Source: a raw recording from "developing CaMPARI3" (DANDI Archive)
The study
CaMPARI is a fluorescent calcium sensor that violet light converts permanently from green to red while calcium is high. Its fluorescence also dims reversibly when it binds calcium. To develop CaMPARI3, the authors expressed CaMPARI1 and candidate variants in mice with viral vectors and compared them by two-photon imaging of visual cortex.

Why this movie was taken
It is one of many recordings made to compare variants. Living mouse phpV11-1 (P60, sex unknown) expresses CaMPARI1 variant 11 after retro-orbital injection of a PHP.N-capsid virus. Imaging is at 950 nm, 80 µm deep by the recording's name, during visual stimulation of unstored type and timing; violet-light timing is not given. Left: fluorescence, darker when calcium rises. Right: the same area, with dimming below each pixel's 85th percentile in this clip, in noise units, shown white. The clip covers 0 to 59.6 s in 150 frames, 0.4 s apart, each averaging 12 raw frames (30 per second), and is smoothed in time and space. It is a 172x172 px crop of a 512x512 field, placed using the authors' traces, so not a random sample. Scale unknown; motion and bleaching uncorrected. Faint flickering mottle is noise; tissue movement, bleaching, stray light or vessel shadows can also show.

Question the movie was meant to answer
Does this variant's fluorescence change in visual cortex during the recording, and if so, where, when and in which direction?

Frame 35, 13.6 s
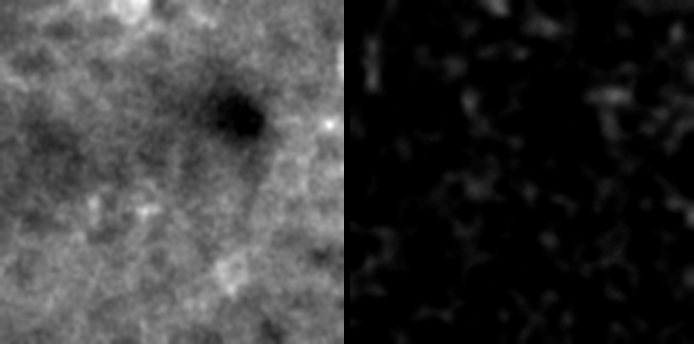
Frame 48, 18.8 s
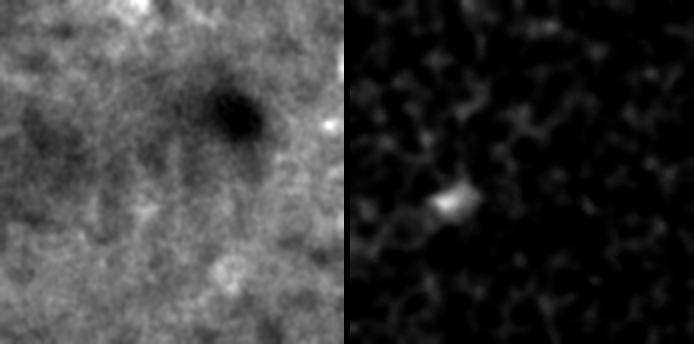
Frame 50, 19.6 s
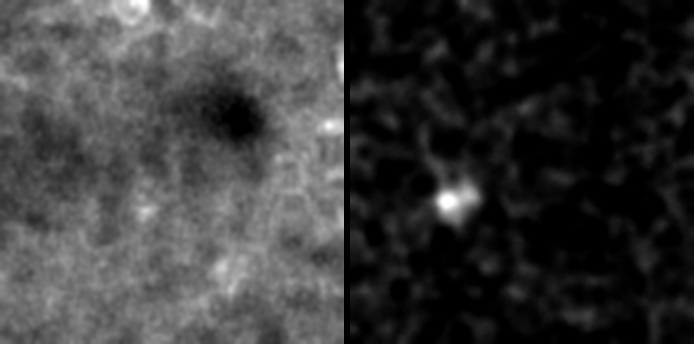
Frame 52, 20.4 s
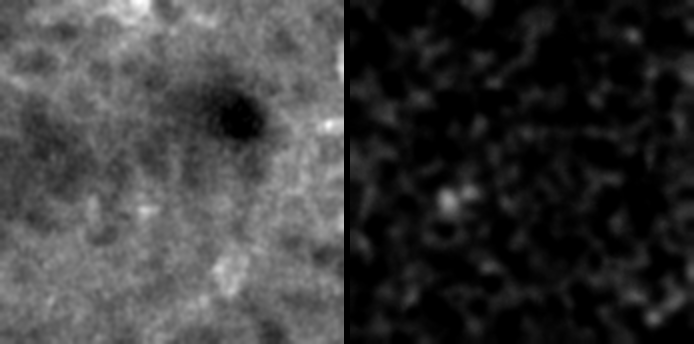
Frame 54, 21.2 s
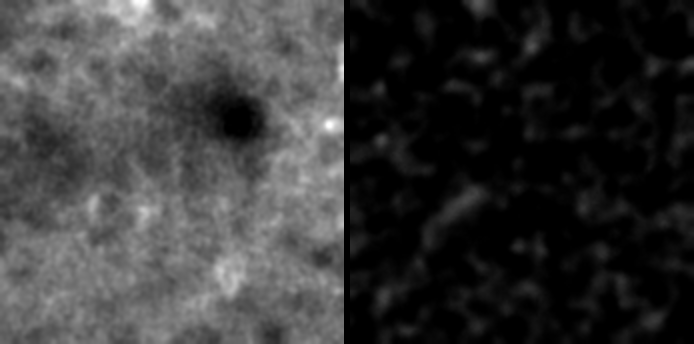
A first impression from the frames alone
One cell gives a single strong, reversible dimming while a ring-shaped neighbour stays silent. Seen: dimming stands out at 18.4-18.8 s, is deepest at 19.2-19.6 s, is split into two spots on opposite sides of the dark centre at 20.4 s, and is gone by 22.0 s. The notes give about 16% loss on the bright rim, 9% on the opposite rim and little more than 1% in the ring-shaped cell below the vessel. Known: this sensor dims on binding calcium. Inference: a somatic calcium transient from a spike burst. Only one strong event in a minute is notable: the cell could be sparsely firing or narrowly tuned, or the sensor could miss single spikes.

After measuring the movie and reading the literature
One visual-cortex cell briefly dims, probably from calcium
In a living mouse, one cell in visual cortex dimmed once in a minute, by up to about 14% at its bright rim for two seconds, and recovered, while none of 79 other spots tested in the same small area did so; this is what a calcium rise would look like with this sensor.

Limits first. The cause was not tested directly: there are no spike recordings, stimulus times, second focal plane or unsmoothed data. What follows concerns one event in one cell.

The cell went dark once in a minute. Its left rim lost 13.8% at 19.2 s, the opposite rim 10.1% and the dark centre 7.5%. The half-width was 1.95 s, and the rim was back within 1% by 22 s. Of 79 other bodies picked automatically in the crop, none showed a comparable event at that or any other time. Added test dips of the same size were found in 79 of 79, but half-size dips in 60 and quarter-size dips in 5, so weaker activity could be missed. The 'silent neighbour' is about 92 raw pixels away and is one of many bodies without an event; it is no special contrast.

Movement is a poor explanation. Frames shifted by at most 0.1 pixel. The best local shift and blur account for 27% of the difference image and 8% of the lost light; fading inside the cell accounts for 67%. Sharpness dips slightly afterwards, within 1.3 sd, and a very local axial movement remains possible. Neuropil fell about 0.9%; subtracting it leaves a 13.5% rim dip.

Raw-data handling could affect appearance but hardly create this. Averaging 12 frames and 0.4 s smoothing broaden it and could hide brief events, but would not make a drop lasting five frames below half depth in one cell. Excerpting does matter: the crop and minute were chosen for a dip, so its presence says nothing about how often cells respond.

Since this sensor dims on binding calcium, a somatic calcium transient is the best explanation. That is an inference, and a spike burst is a further one. Clear similar events occur in ring-shaped cells in two of five other movies, a weaker one of unverified shape in a third, and none in two.

Whether a stimulus caused it is open. One of six movies has a strong 8 s rhythm, and a related protocol of 4 s gratings fits the recording length. On that borrowed clock the dip begins 1.2 s after a grating. Against this, only one of six cycles responded, this movie lacks the rhythm, and event phases do not cluster once smaller events are included.

PMC9871923 already reports dimming of single V1 neurons with CaMPARI1 at 950 nm. What remains is that variant 11, delivered through the blood, does so too. The CaMPARI3 paper was not found. The observation is real and ordinary.

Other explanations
(1) Focal shift or tissue movement, 4%: against, shifts within 0.1 px, unchanged structure correlation, no matching change in 79 other bodies, and shift plus blur accounts for 8% of the lost light. A very local axial movement cannot be excluded without a z-stack.
(2) Noise or selection, 1%: the crop was chosen for a dip, but detrended z is -10.8 against a largest rise of 5.9.
(3) Neuropil or haemodynamic darkening, 2%: neuropil did fall about 0.9%, but subtraction leaves a 13.5% rim dip.
(4) Bleaching or photoconversion, under 1%: full recovery within 2-3 s.
(5) Spontaneous and not evoked, about 50% (a rival on origin, not on the calcium reading): not separable, and 1 of 6 cycles responding leans this way.
(6) Silent neighbour as a biological contrast: not supported. The ring cell is distant and merely lacks a comparable event (template amplitude -0.03, sd 0.07); so do all 79 bodies tested.

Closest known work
Nearest, PMC9871923 (opened in part): CaMPARI1 and CaMPARI2 green fluorescence in mouse V1 at 950 nm, 30 Hz, 512x512; some neurons dim during gratings, tuned and oriented cells are counted. Same: sensor family, area, wavelength, sign, single-cell dimming. Differs: original CaMPARI1 and not variant 11, local AAV and not retro-orbital PHP.N, trial statistics and not one event. What is left as new is only that variant 11 by this route also dims in 1 cell here and in 1 clear cell of 1 other variant 11 mouse: a routine detail. PMC6202339 (opened in part): CaMPARI2 responses of V1 cells to gratings; CaMPARI1's slow calcium unbinding. PMC10570384 (opened in part): mainly photoconversion, mentions dynamic recording. PMC10213453 (not opened, search entry only): sensory responses after intravenous AAV calcium sensors.

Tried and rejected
8 s folding of all six movies: strong in 1 of 6 (rec_15978684; R2 0.58), weak in rec_15978768 (0.17, best at 9 s), 0.02-0.06 in the other four, pooled R2 at 8 s only 0.024 and no better than other periods. In rec_15978684 the raw amplitude is similar in dark and bright pixels (1.8-2.2 units), so it may be monitor light or additive background; I use it only as a possible clock. Phase clustering of the largest events in four movies: p 0.051, and 0.45 with two smaller events added. Rise/decay fit: degenerate, amplitude at its bound, so not reported. A local 'rise' at (92,240) in the high-passed search (z 5.9) lies beside the dip; the unfiltered dark patch nearby rose 1.5%, within its 1.7% sd, so it is probably the filter's surround. My first report said ring cells in three of five movies and called the far ring a neighbour; both are corrected here.

